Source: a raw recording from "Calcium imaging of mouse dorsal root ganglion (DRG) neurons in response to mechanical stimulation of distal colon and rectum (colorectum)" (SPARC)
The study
The authors keep DRGs connected to the colorectum ex vivo, apply mechanical and then chemical stimuli to the gut, and image the ganglia to characterise colorectal afferents and map them across spinal levels.

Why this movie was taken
It is one of many recordings across ganglia, mice and stimuli, not chosen for what it shows. It films the L1 ganglion of a male mouse, 25.8 weeks, zymosan group (not explained further). VGLUT2 sensory neurons express GCaMP6f (brighter when calcium rises); widefield. The file name indicates mucosal shear, fluid flow along the colorectal lining; onset times are not recorded. Only a small share of the neurons serve the colon. Top: fluorescence as deposited, reduced in size. Bottom: same field, aligned, each spot's rise over its baseline relative to its surroundings (black none, white 4%), lightly smoothed in space and time; it hides field-wide changes, and focus shifts, movement or debris can light it up. Rings or crescents are probably dust. 175 frames, 0 to 34.8 s, one in 12 kept, so brief events can be missed. Scale not recorded; the record's pixel size and frame rate do not fit this file.

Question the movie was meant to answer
Do any neurons in this ganglion change their calcium signal during the recording, and if so, which ones, when and for how long?

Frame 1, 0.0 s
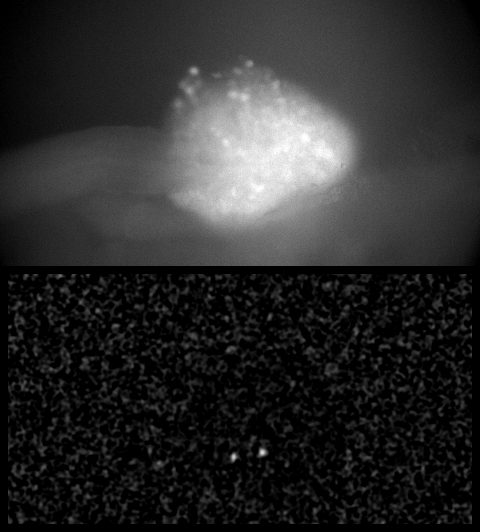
This dorsal root ganglion holds the cell bodies of sensory neurons, whose single axon splits into one branch to the periphery and one to the spinal cord. Colorectal afferents in L1 generally reach the gut through lumbar splanchnic nerves. Shear along the mucosa should open mechanically gated channels in their endings, directly or through signals from the epithelium; spikes that reach the soma open voltage-gated calcium channels, and GCaMP6f brightens. The recording asks which somata receive such spikes. Zymosan, a yeast-wall irritant, is used elsewhere to sensitise colonic afferents, but its role here is unstated.

Packed VGLUT2 somata make the ganglion bright, with separate cells visible along one margin and a dimmer band, probably nerve or root, leaving one side. This resting brightness mixes indicator level, depth and resting calcium, so a bright soma is not necessarily a firing one.

Two neighbouring spots near the opposite margin already stand above baseline, and each lies over a bright, soma-sized body. Both neurons probably have raised calcium, from ongoing firing or a response begun before filming; a slight focus shift could mimic this. The rest of the ganglion shows only noise-level speckle, so no broad local recruitment is evident, and whether shear has started is unknown.

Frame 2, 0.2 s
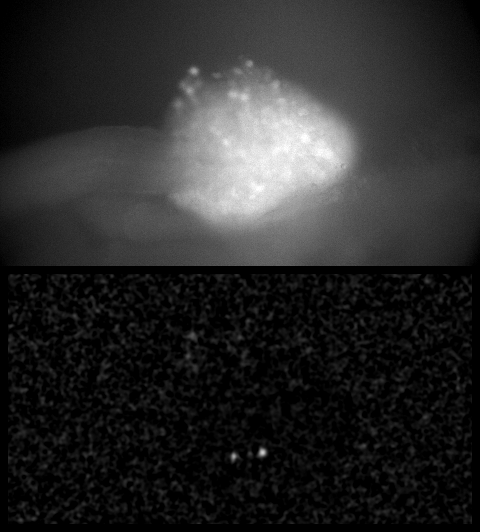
The same two neurons keep their calcium raised, each holding a compact signal of about the same strength over its bright soma. Calcium in a DRG soma typically takes from several tenths of a second to seconds to clear after a burst, and the map is smoothed in time, so 0.2 s of persistence cannot separate continued firing from the slow tail of an earlier one. It does make a single-frame noise flicker less likely.

Among the separate cells along the opposite margin, two or so somata carry a very faint signal, about 1% above baseline. It is as strong at 0.0 s, where the noisier first map hid it, so these cells are not starting to respond. Several of them share it, and sharp-edged, isolated cells are where a slight tissue or focus shift gives a false rise, so I would not call them active. No other neuron stands out. The weaker background speckle probably reflects the smoothing rather than any quieting of the ganglion.

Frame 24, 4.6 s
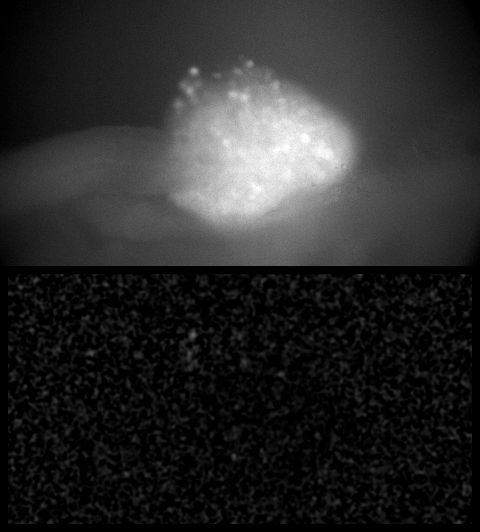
Calcium returns close to baseline in both active neurons, but on different schedules. The one nearer the ganglion's blunt end holds its rise to about 1.6 s, then fades over roughly two seconds and is nearly gone by 3.8 s. Its neighbour fluctuates but stays clearly raised to about 4.2 s and leaves only a trace at 4.6 s. Such staggered declines argue against the shared focus shift I allowed for earlier, and suggest two cells whose spiking stopped or slowed separately while pumps and exchangers cleared the calcium. Whether shear drove them remains unknown.

A third neuron, just inside the margin with the separate cells, produces a short transient. Its calcium is at baseline through 3.4 s, jumps within about 0.2 s near 3.8 s, and has lost most of the rise by 4.6 s. A fast jump with a decay of under a second resembles the response of DRG somata to one or a few spikes; GCaMP6f in this kind of preparation can resolve single action potentials (PMC6513768).

The separate marginal somata keep their faint signal without growing, so they give no sign of a developing response.

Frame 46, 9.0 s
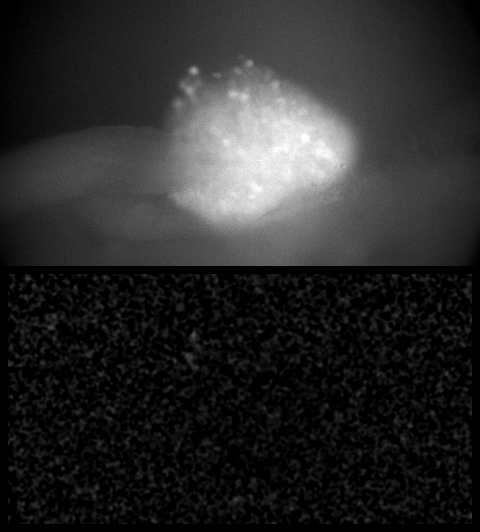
A fourth neuron, toward the blunt end, becomes active as the gut stimulus probably begins. From 4.8 s the whole ganglion starts to tremble very slightly. Other shear recordings in this dataset tremble in the same way, while distension recordings of this ganglion shift in steps instead, so the trembling probably marks fluid being driven along the colorectum. The fourth neuron's calcium rises from 5.2 s, dips near 5.8 s, peaks at 6.6 s and is largely gone by 7.8 s. Its peak matches the third neuron's first one, and the compact, fixed spot is not what trembling alone would produce. Two bursts of shear-evoked spikes would fit, since mucosal afferents typically answer light stroking with a brief burst (PMC6288476), but one onset could also be chance.

The third neuron, just inside the margin with the separate cells, fires again: its calcium jumps at 7.0 s, peaks at 7.2 s and decays to near baseline by 9.0 s. This repeat comes about 3.2 s after a first transient that preceded the trembling, so this cell need not be driven by flow.

The first two neurons settle to baseline. The marginal somata flicker without a trend.

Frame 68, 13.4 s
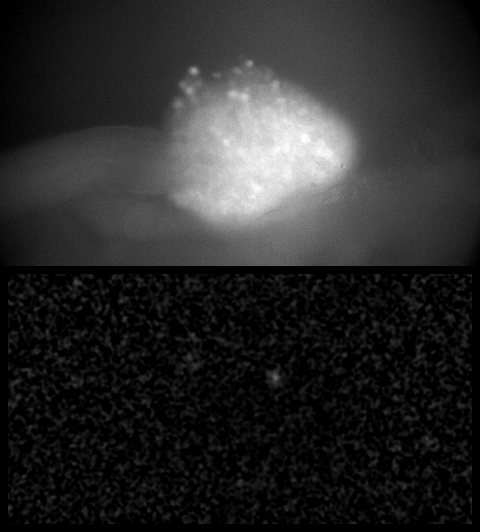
A different cell, close beside the third neuron, now holds its calcium raised. The signal begins near 10.8 s, climbs to a plateau by 12.0 s and stays near that level to 13.4 s. It is centred about one soma-width from the third neuron, away from the blunt end, spreads roughly twice as widely and is weaker than that cell's transients. Light from a deeper, out-of-focus soma would look like this, so a neighbour is probably firing while the third neuron itself stays nearly silent.

A single short burst should be fading by then, as the earlier transients did within about a second, so continued or repeated spiking probably keeps calcium entering this deeper cell as fast as it is cleared. The slow climb, unlike the third neuron's jump within about 0.2 s, fits a train of spikes too.

The first two neurons and the fourth stay quiet, and the marginal somata keep only their faint signal. The ganglion is still trembling, so the flow probably continues. A rise confined to one site argues against tissue movement as its cause, and against broad recruitment by shear.

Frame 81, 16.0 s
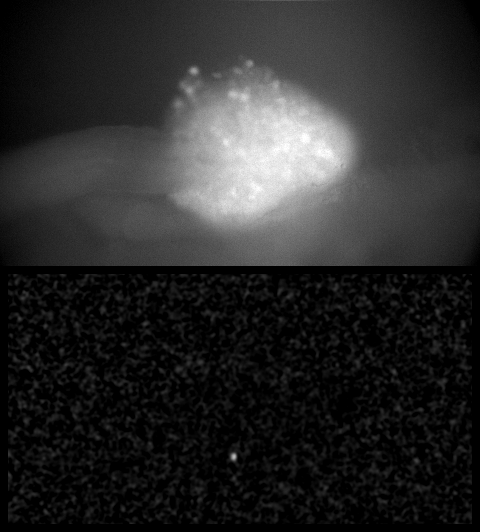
Activity passes from one neuron to another. The deeper cell beside the third neuron keeps its calcium raised to about 13.8 s, then drops sharply by 14.2 s, so its longer discharge has probably ended. The third neuron itself produces no transient.

A neuron near the opposite margin becomes active, at the same place as the longer-lasting member of the first pair. Its calcium starts to rise at about 13.6 s, is clear by 14.4 s and strengthens through 16.0 s. A climb over about 2 s suggests repeated spikes bringing calcium in faster than pumps and exchangers remove it. The signal's compactness fits a sharply focused soma; its fixed place and steady growth make drifting debris less likely. Its partner stays at baseline, so the two cells are not locked together.

The separate marginal somata now lose part of their faint signal together, as a slow focus or brightness drift would make them do. No other neuron is clearly recruited. The trembling that probably marks flow has been steady since 4.8 s, so this cell's late start is not a prompt response to flow onset. Delayed shear drive and spontaneous discharge both remain possible.

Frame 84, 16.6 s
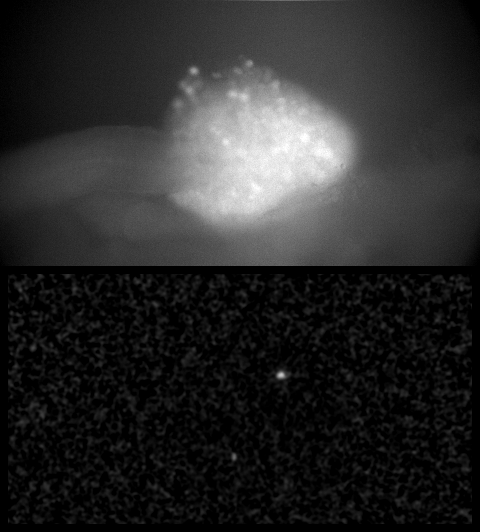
The third neuron, just inside the margin with the separate cells, fires again while the neuron near the opposite margin weakens but stays active. The third neuron is near baseline at 16.0 s and jumps at 16.4 s to a compact signal that peaks at 16.6 s. A rise this fast fits one or a few spikes opening the soma's calcium channels. The signal sits exactly where this cell's transients at 3.8 and 7.0 s did, and about 9.4 s separates this onset from the last, so it fires repeatedly but without a fixed rhythm.

The other neuron's signal falls to about half by 16.6 s, from 2.4% to 1.3% above baseline. A loss of about half in 0.6 s is compatible with ordinary calcium clearance after spiking slows, since single-spike signals in DRG somata have been reported to decay with a time constant near 0.7 s (with GCaMP6s, PMC5898788). It therefore gives no reason to prefer a particle or focus change. No broader recruitment appears.

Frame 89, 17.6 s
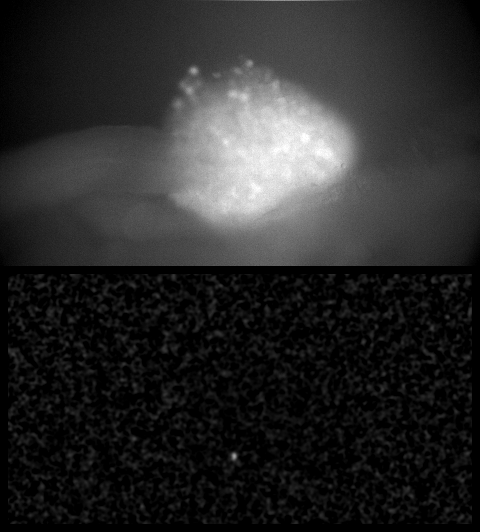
The third neuron ends a short discharge while the neuron near the opposite margin strengthens again. The third neuron's calcium peaks around 16.6 s, falls steadily through 17.0 s and is close to the noise by 17.6 s. The whole transient lasts roughly 1 s, like its first two and unlike the broad, sustained signal of the deeper cell beside it at 11 to 14 s. Probably only one spike or a brief group reached this soma, and pumps and exchangers then cleared the calcium without further entry.

The other neuron recovers from its dip at 16.6 s by 17.0 s and strengthens further by 17.6 s, at the same place over a bright soma. The signal never reached baseline, so the cell probably slowed its firing and then sped up rather than stopping. The opposite trends in the two cells argue against one shared movement and suggest independent inputs or spontaneous firing. No other neuron joins them.

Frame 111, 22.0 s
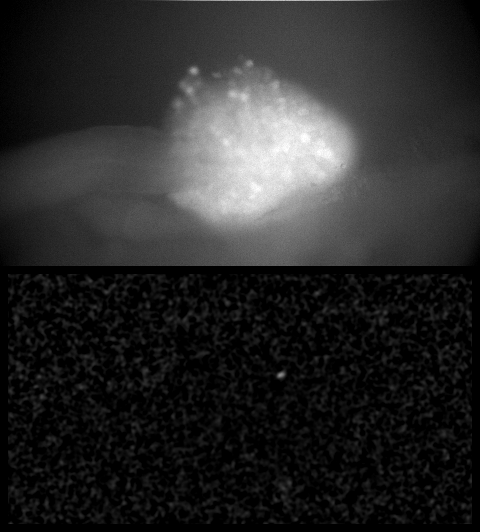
The third neuron, just inside the margin with the separate cells, begins another discharge: its site stays at baseline through 21.2 s, jumps at 21.6 s, peaks at 21.8 s and is already falling at 22.0 s. Calcium entry at that soma outran clearance within about 0.4 s, which fits one spike or a short burst. This onset follows the last by about 5.2 s, after gaps of 3.2 and 9.4 s, so the cell fires recurrently with no steady rhythm or trend. Its firing did not obviously quicken when the trembling that probably marks flow began, which favours spontaneous discharge, though so few events cannot exclude drive from the gut.

The neuron near the opposite margin winds down first. Its calcium falls from 17.8 s to a low point at 19.2 s without quite reaching baseline, climbs again to a clear second peak at 20.2 s, about three quarters as strong as before, and is lost by 21.8 s. Fading and then regaining strength over a second suggests two bouts of spiking; its partner stays quiet throughout.

No other soma is clearly recruited, so activity remains sparse and unsynchronised.

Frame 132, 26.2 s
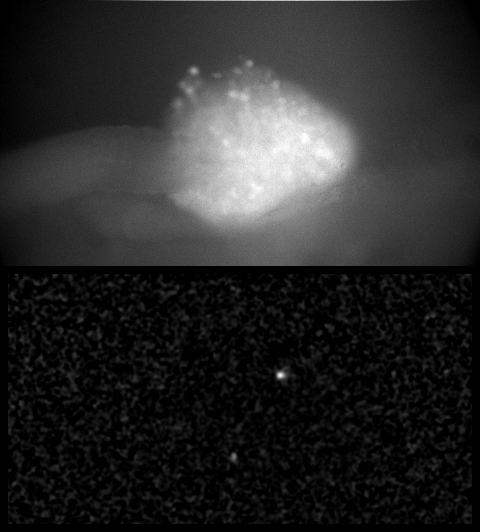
Two neurons become active close together after a quiet spell. The third neuron's discharge, which peaked at 21.8 s, is brief and nearly gone by 22.8 s. Its surroundings then show only faint, diffuse signal from about 24 s before its soma jumps at 26.0 s to a compact peak at 26.2 s, stronger than the one before. More spikes in the burst would fit. This onset comes about 4.4 s after the last, so the gaps stay irregular. The diffuse signal probably comes from a deeper cell nearby, because it is broader than the soma's own transients.

Near the opposite margin, calcium rises at the place of the longer-lasting member of the first pair. It starts from about 25.2 s and climbs over 0.8 s, so it leads the third neuron's jump and rises more slowly, as repeated spikes adding up would do. A shared drive, such as a pulse of shear, could recruit both, but the different starts fit two independent cells at least as well. The ganglion had been trembling for over 20 s by then, so neither is a prompt response to flow onset. One coincidence cannot settle this.

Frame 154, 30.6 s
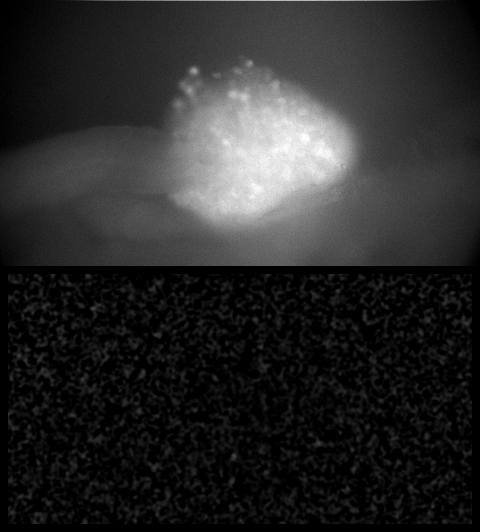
The third neuron, just inside the margin with the separate cells, fires two discharges in quick succession before falling quiet, and the stimulus probably ends between them. Its calcium drops from the 26.2 s peak to near baseline by 27.8 s, jumps at 28.2 s to its strongest level so far at 28.4 s, then fades through 29.2 s and is almost gone at 30.6 s. A gap of about 2.2 s, the shortest so far, again speaks against a fixed rhythm. A diffuse glow beside this soma outlasts the first peak but does not surround the second, so a deeper neighbour may have added to it.

The trembling stops at about 27 s, after some 22 s, so flow along the gut has probably ended. Neither active cell falls silent then, which suggests that flow was not needed to keep them firing.

The neuron near the opposite margin stays raised from 26.2 s with a dip at 28.2 s, peaks at 29.4 s and keeps only a weak signal at 30.6 s. Because it peaks as the third cell declines, the two are not following one drive closely.

A faint signal beside it, toward the blunt end, lies where its original partner was and probably is that cell firing weakly, from about 26.4 to 30 s.

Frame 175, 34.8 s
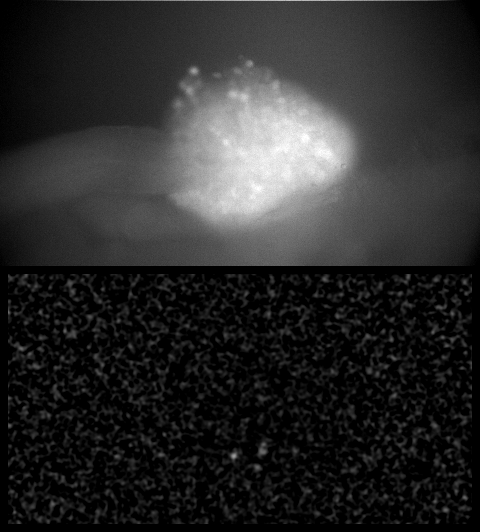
After a lull, the third neuron, just inside the margin with the separate cells, fires again while activity moves through a small cluster near the opposite margin. The third neuron's site is at baseline at 32.0 s, jumps at 32.6 s, peaks at 33.0 s and is nearly gone by 34.0 s, so another short burst probably reached its soma, about 4.4 s after the last.

The shorter-lasting member of the first pair, nearer the blunt end, shows a faint rise at 32.0 s, climbs in two steps to a peak at 34.0 s and weakens by 34.8 s, which fits renewed firing and supports its weak activity earlier. A separate body beside it, closer to the margin, brightens from about 32.6 s to a peak at 34.2 s and is probably a fifth neuron, though its similar timing allows a shared signal. The longer-lasting partner rises last, from about 33.2 s, and is strongest at 34.8 s, when the film ends.

Across the recording, a few neurons fire repeatedly and largely independently. The third neuron and the first pair are active before, during or after the trembling that probably marks flow, so most of this looks like ongoing discharge. Only the fourth neuron started promptly with it.

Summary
Each DRG neuron sends one axon branch to its target and one to the spinal cord. Spikes that reach its soma let calcium in through voltage-gated channels, and pumps and exchangers then remove it; GCaMP6f reports the balance. Here activity stayed sparse. Two neighbours near the margin opposite the separate cells began with raised calcium and fell close to baseline by about 5 s. A third neuron, just inside the margin with the separate cells, produced seven abrupt transients, starting near 3.8, 7.0, 16.4, 21.6, 26.0, 28.2 and 32.6 s and lasting about 1 to 2 s each. A broader, sustained rise beside it at 10.8 to 14 s probably came from a deeper neighbour. The longer-lasting member of the first pair was active again from about 14 to 21 s, 25.5 to 31 s and toward 34.8 s. Its partner returned weakly from about 26.4 s and clearly from 32.6 s. A fourth neuron fired at 5.2 to 7.6 s. Most somata, including the separate marginal cells, showed no clear response; the marginal cells' faint early signal faded together, probably by drift.

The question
Yes, a few do. The third neuron almost certainly changes its calcium repeatedly. It is active at 16.6 and 22.0 s and silent at 0.0, 9.0 and 34.8 s. The first pair very probably changes too, for 1 to 7 s at a time: both are raised at 0.0 and 34.8 s, neither at 9.0 s, and only the longer-lasting one at 16.6 s. The fourth neuron (5.2 to 7.6 s) and the fifth (32.6 s to the end) are probable, the deeper neighbour likely. Stimulus times are not recorded, but the ganglion trembles from 4.8 to about 27 s, as in other shear recordings and unlike distension recordings of this ganglion, so flow probably ran then. The movie cannot prove that shear caused any response or that these cells serve the colon, and sampling may miss brief events.

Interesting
1. The fourth neuron starts about 0.4 s after the trembling. Mucosal afferents are usually silent at rest and answer stroking with a brief burst (PMC6288476), so it is the best candidate for a shear response. Confidence is low: in another focal plane of this ganglion, a soma at nearly the same place fires soon after shear begins but also irregularly during distension. Repeated, logged flow would test it.

2. The third neuron fires at irregular gaps of about 2 to 9 s, once before the trembling, four times during it and twice after, at similar rates. This suggests spontaneous discharge, perhaps favoured by zymosan. Its fast rise and decay could reflect as little as one spike, since GCaMP6f resolves single spikes in this kind of preparation (PMC6513768). Confidence is moderate. Recording without flow, lidocaine on the gut nerve and simultaneous electrical recording would test it.

3. The first pair overlaps at both ends of the film, but one fires alone from 14 to 21 s. The shorter-lasting member and the fifth neuron rise almost together at the end. Colonic inflammation increases coupling among the satellite glia around DRG somata (PMC4602093), which could link neighbours, but chance or shared input could too. Confidence is low; longer correlation analysis and gap-junction blockers would test it.

